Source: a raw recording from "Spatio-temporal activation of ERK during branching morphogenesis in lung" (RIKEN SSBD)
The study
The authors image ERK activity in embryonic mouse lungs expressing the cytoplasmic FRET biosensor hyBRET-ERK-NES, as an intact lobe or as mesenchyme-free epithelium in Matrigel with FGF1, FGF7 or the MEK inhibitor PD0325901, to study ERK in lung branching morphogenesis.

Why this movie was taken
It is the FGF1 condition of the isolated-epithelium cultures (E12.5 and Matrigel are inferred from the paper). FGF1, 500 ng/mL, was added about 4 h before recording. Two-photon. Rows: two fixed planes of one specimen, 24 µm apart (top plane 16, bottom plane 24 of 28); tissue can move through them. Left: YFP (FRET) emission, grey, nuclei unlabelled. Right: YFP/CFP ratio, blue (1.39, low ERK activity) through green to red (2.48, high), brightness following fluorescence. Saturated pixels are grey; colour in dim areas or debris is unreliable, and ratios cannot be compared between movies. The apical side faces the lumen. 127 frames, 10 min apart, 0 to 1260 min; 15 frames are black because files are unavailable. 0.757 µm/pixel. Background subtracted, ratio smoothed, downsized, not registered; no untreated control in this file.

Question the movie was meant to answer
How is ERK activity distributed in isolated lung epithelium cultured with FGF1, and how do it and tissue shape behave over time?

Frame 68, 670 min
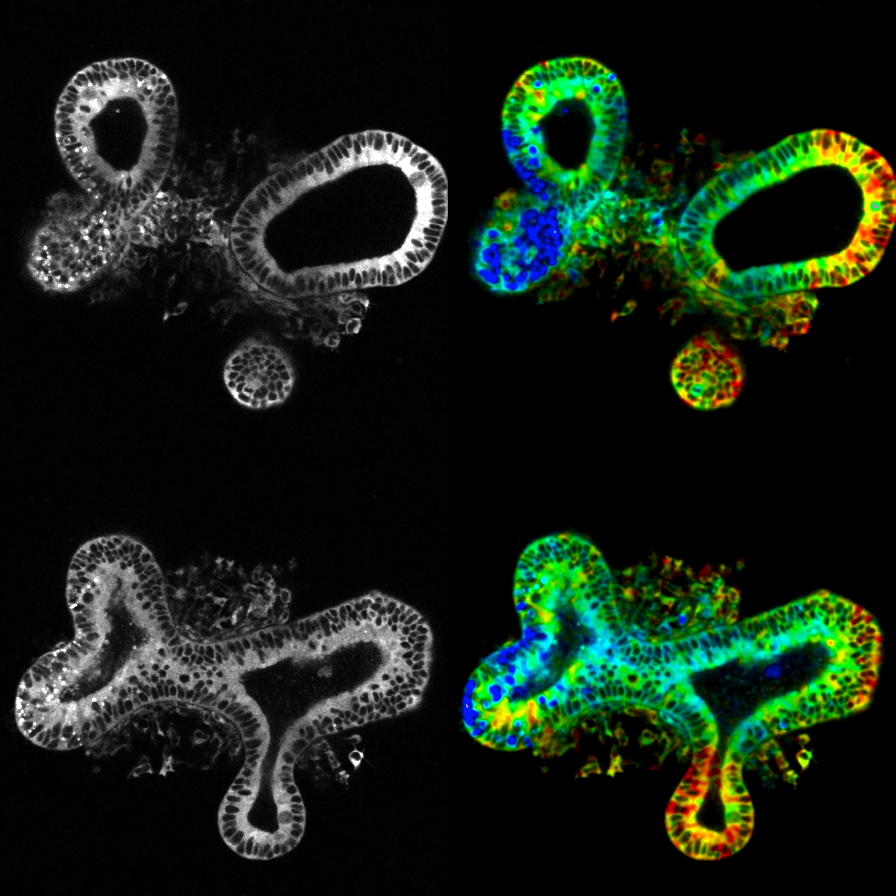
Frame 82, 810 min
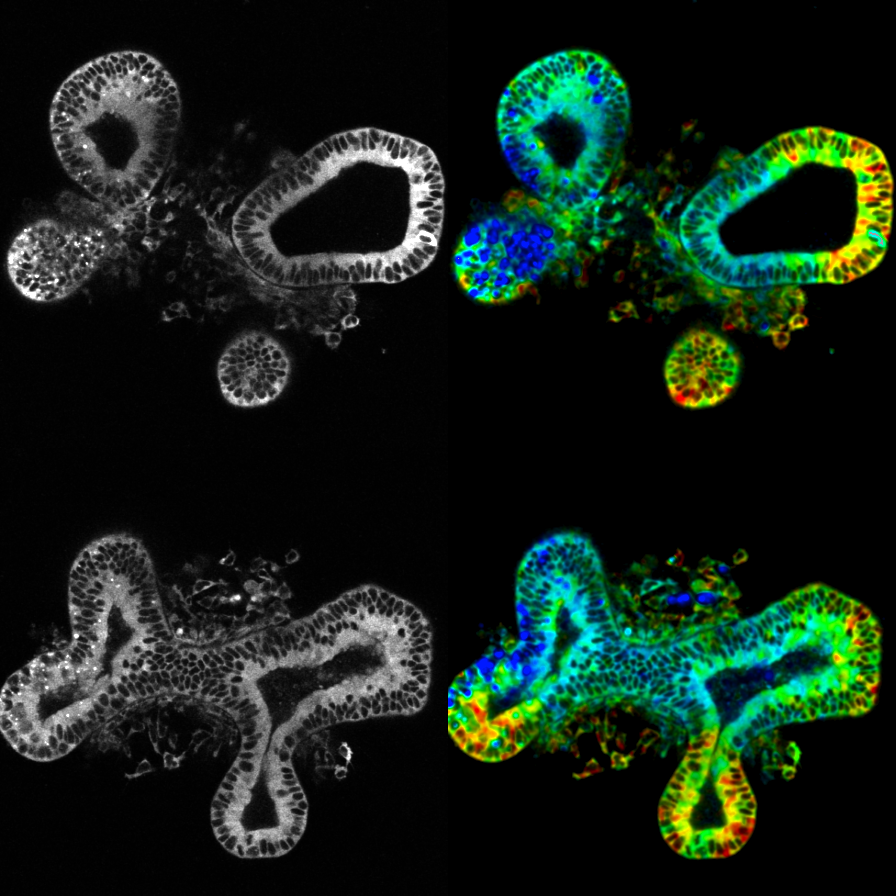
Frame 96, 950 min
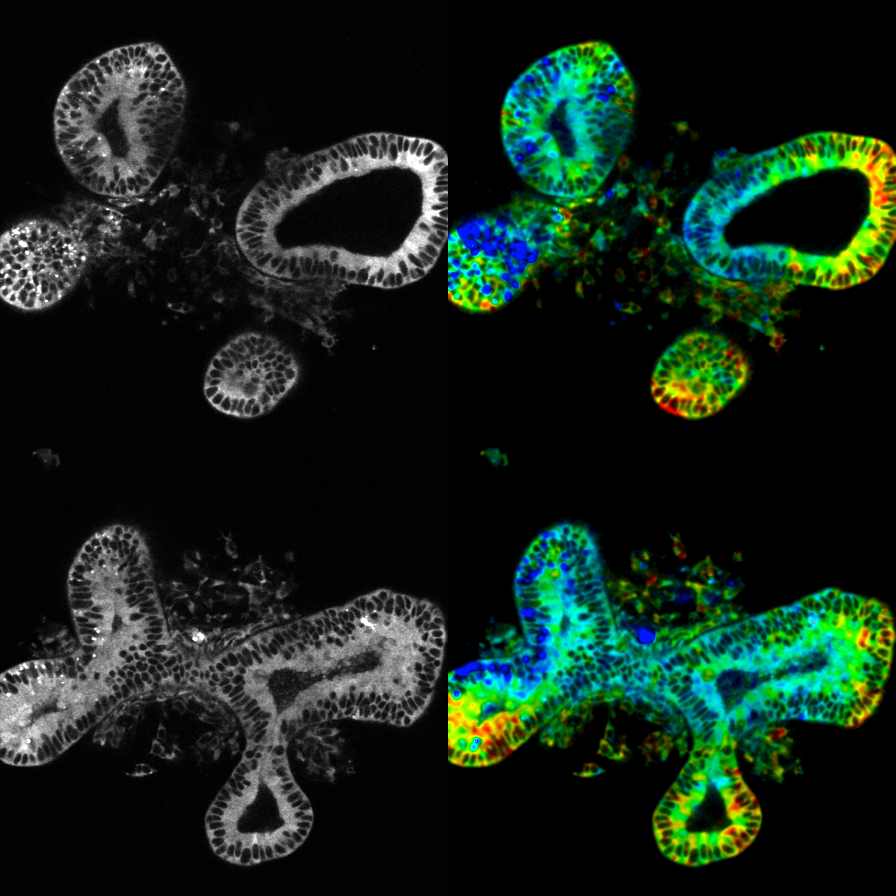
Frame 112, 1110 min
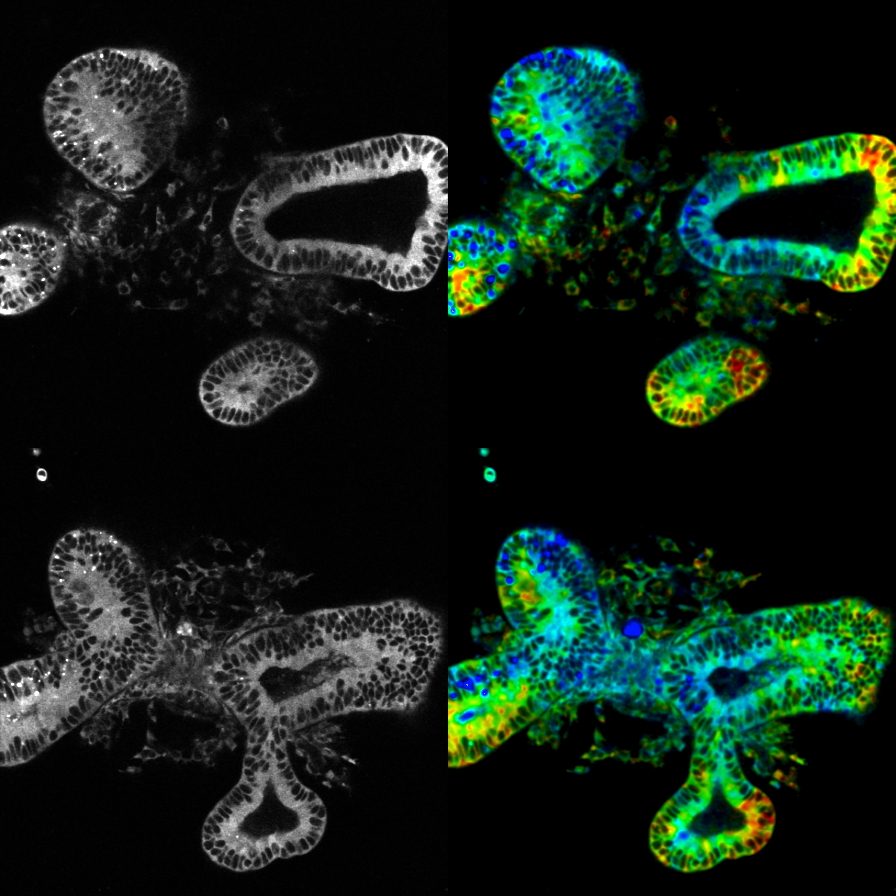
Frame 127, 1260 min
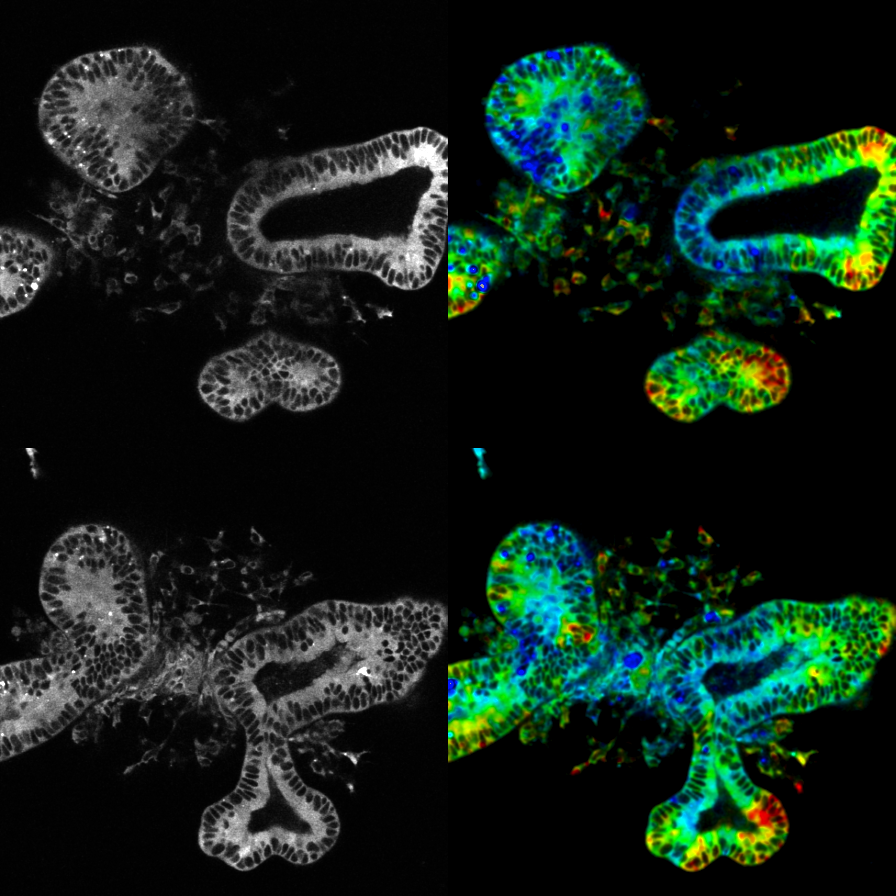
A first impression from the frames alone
The bud's strongest ERK pole switches from one future daughter tip to the other before the tip splits. Seen: at about 900-970 min the highest ratios in the upper disc lie on its outer side, away from the large lobe. At 1000-1040 min both ends are high. From 1110 min the end nearer the large lobe dominates and stays dominant as the cleft forms; the deeper plane already showed high ratios on that side from about 970 min. Inference: the tip may pass from one pole to two poles to an unequal pair, as expected if two ERK-high groups compete or if a second tip centre forms beside a fading one. This is more specific than saying that two peaks accompany a dent, and it could explain why the daughters are unequal. Main alternative: an ERK-high patch present in 3D throughout tilts into the upper plane.

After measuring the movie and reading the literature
Splitting lung bud ends with unequal ERK tips
In one splitting lung bud the stronger ERK signal appears to jump from one future tip to the other in one of two optical slices but not in the other, so the jump is at least partly tissue moving through the slice, although the two tips do become more unequal.

The test that would decide this, a registered 28-plane stack, cannot be run here: the movie gives two fixed planes of one bud, and the raw data are thereby excerpted in a way that can itself produce an apparent switch.

The bud splits late in the movie. In the upper plane the reader's reversal is real: the end away from the large lobe (left) has the higher ratio in 27/27 readable frames from 760 to 1050 min, and the end facing it (right) in 15/15 from 1060 min. Four further measures agree on the reversal, with some mixed frames at 930-1050 min. It precedes the clear upper-plane cleft at about 1160-1180 min.

The plane 24 µm away does not switch. Right is already stronger in 13-15 of 15 frames at 760-920 min, depending on the measure, and in 28/28 afterwards by all four. So the right domain was no latecomer. Meanwhile the upper plane's right end changes from a tangential cap with small round nuclear profiles to a radial rosette, and its centre-to-rim YFP ratio rises from 0.72 to 2.16. Tissue passing through the plane therefore contributes to the apparent jump.

Movement alone is probably not all. In its better plane, left falls by all four measures. Right is flat by two (basal strip, whole half) and rises by two (extreme-point disc 2.203 to 2.347; free maximum 2.300 to 2.389). This counts against my first reading, that right merely stays constant, which rested partly on deep masks containing loose cells. Also against a special fading of left: its free maximum falls by 0.08, no more than the large lobe's decline of about 0.11, and deep left partly recovers late.

The best reading is two coexisting domains at different depths that become unequal, with the right lobe entering the upper plane. Seen: the reversal in one plane, its absence in the other, the section change. Untested: identity of the right domain between planes, competition, and any effect on daughter size. The right daughter is the smaller one in both planes but gains area, part of which may be tissue entering the plane.

FGF7 contains no new split; its one two-cornered tip begins unequal and evens out as the dent opens. 

Nearest published: p-ERK in both nascent tips of bifurcating mouse lung (PMC6156511), ERK at convex parts of isolated lung epithelium (PMC11364422) and at mammary daughter fronts (PMC10300433). What remains new is a time course of inequality in a single bud. The source paper could not be read.

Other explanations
1. True hand-over or competition: L falls and R rises in the tissue itself. For: L falls in 4 of 4 measures and R rises in 2 of 4; R also rises relative to the large lobe (deep +0.109 to +0.215, a check, on masks that may include loose cells). Against: in the deep plane R is already the stronger from 760 min, so no change of winner there; R is flat in 2 of 4 measures. About 0.27.

2. Pure tilt of a constant 3D pattern. For: the section change; a left maximum could have moved to an unseen depth; the left maximum loses no more than the large lobe does. Against: L falls in both planes by basal strip and whole half, and R rises by two measures. About 0.1.

3. Noise, bleaching or display artefact as the whole cause. Against: the two ends are compared within the same frame and five measures agree on the upper reversal. Below 0.03.

4. ERK follows the curvature of each growing lobe: compatible with all of the above and not tested, because 2D curvature of a moving section is not surface curvature.

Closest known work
Nearest: PMC6156511 (opened in passages): E12.5 mouse lung planar bifurcation, p-ERK1/2 higher in both nascent tips than in the cleft, and high in bud tips of mesenchyme-free endoderm with FGF10. Differs: fixed staining; no comparison of the two daughters over time in the passages read.

PMC11364422 (opened in passages): mesenchyme-free lung explants, FGF10, ERK FRET correlating with cross-sectional curvature (R2 0.41 at E12.5, 0.45 at E13.5, 0.0031 at E14.5). Differs: ERK maps after 18 h, no daughter-tip time course in the passages read.

PMC10300433 (opened in passages): mammary, pERK at both daughter fronts relative to the branch point. Differs: fixed tissue, other organ.

PMC5954160 (abstract only): VDCC-induced ERK and salivary clefting. PMC4760680 (abstract only): Ret/Etv4-directed ureteric tip cell movements.

Left as new: only a live record, in one bud, of two daughter ERK domains becoming unequal.

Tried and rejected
The first segmentation failed and was redone. The deep outer-quarter masks of a check admitted loose cells; they were re-measured with these removed, which kept the absence of a deep switch but overturned my earlier statement that R is simply constant. Normalising to the large lobe suggests R strengthens. Large-lobe corners show no sustained reversal (2.157/2.146 at 930-980 min, 2.125/2.055 at 1230-1260), but that lobe leaves the field. Sectional areas before about 1220 min have no defined cleft, and gain of area in the upper plane includes tissue entering the plane.

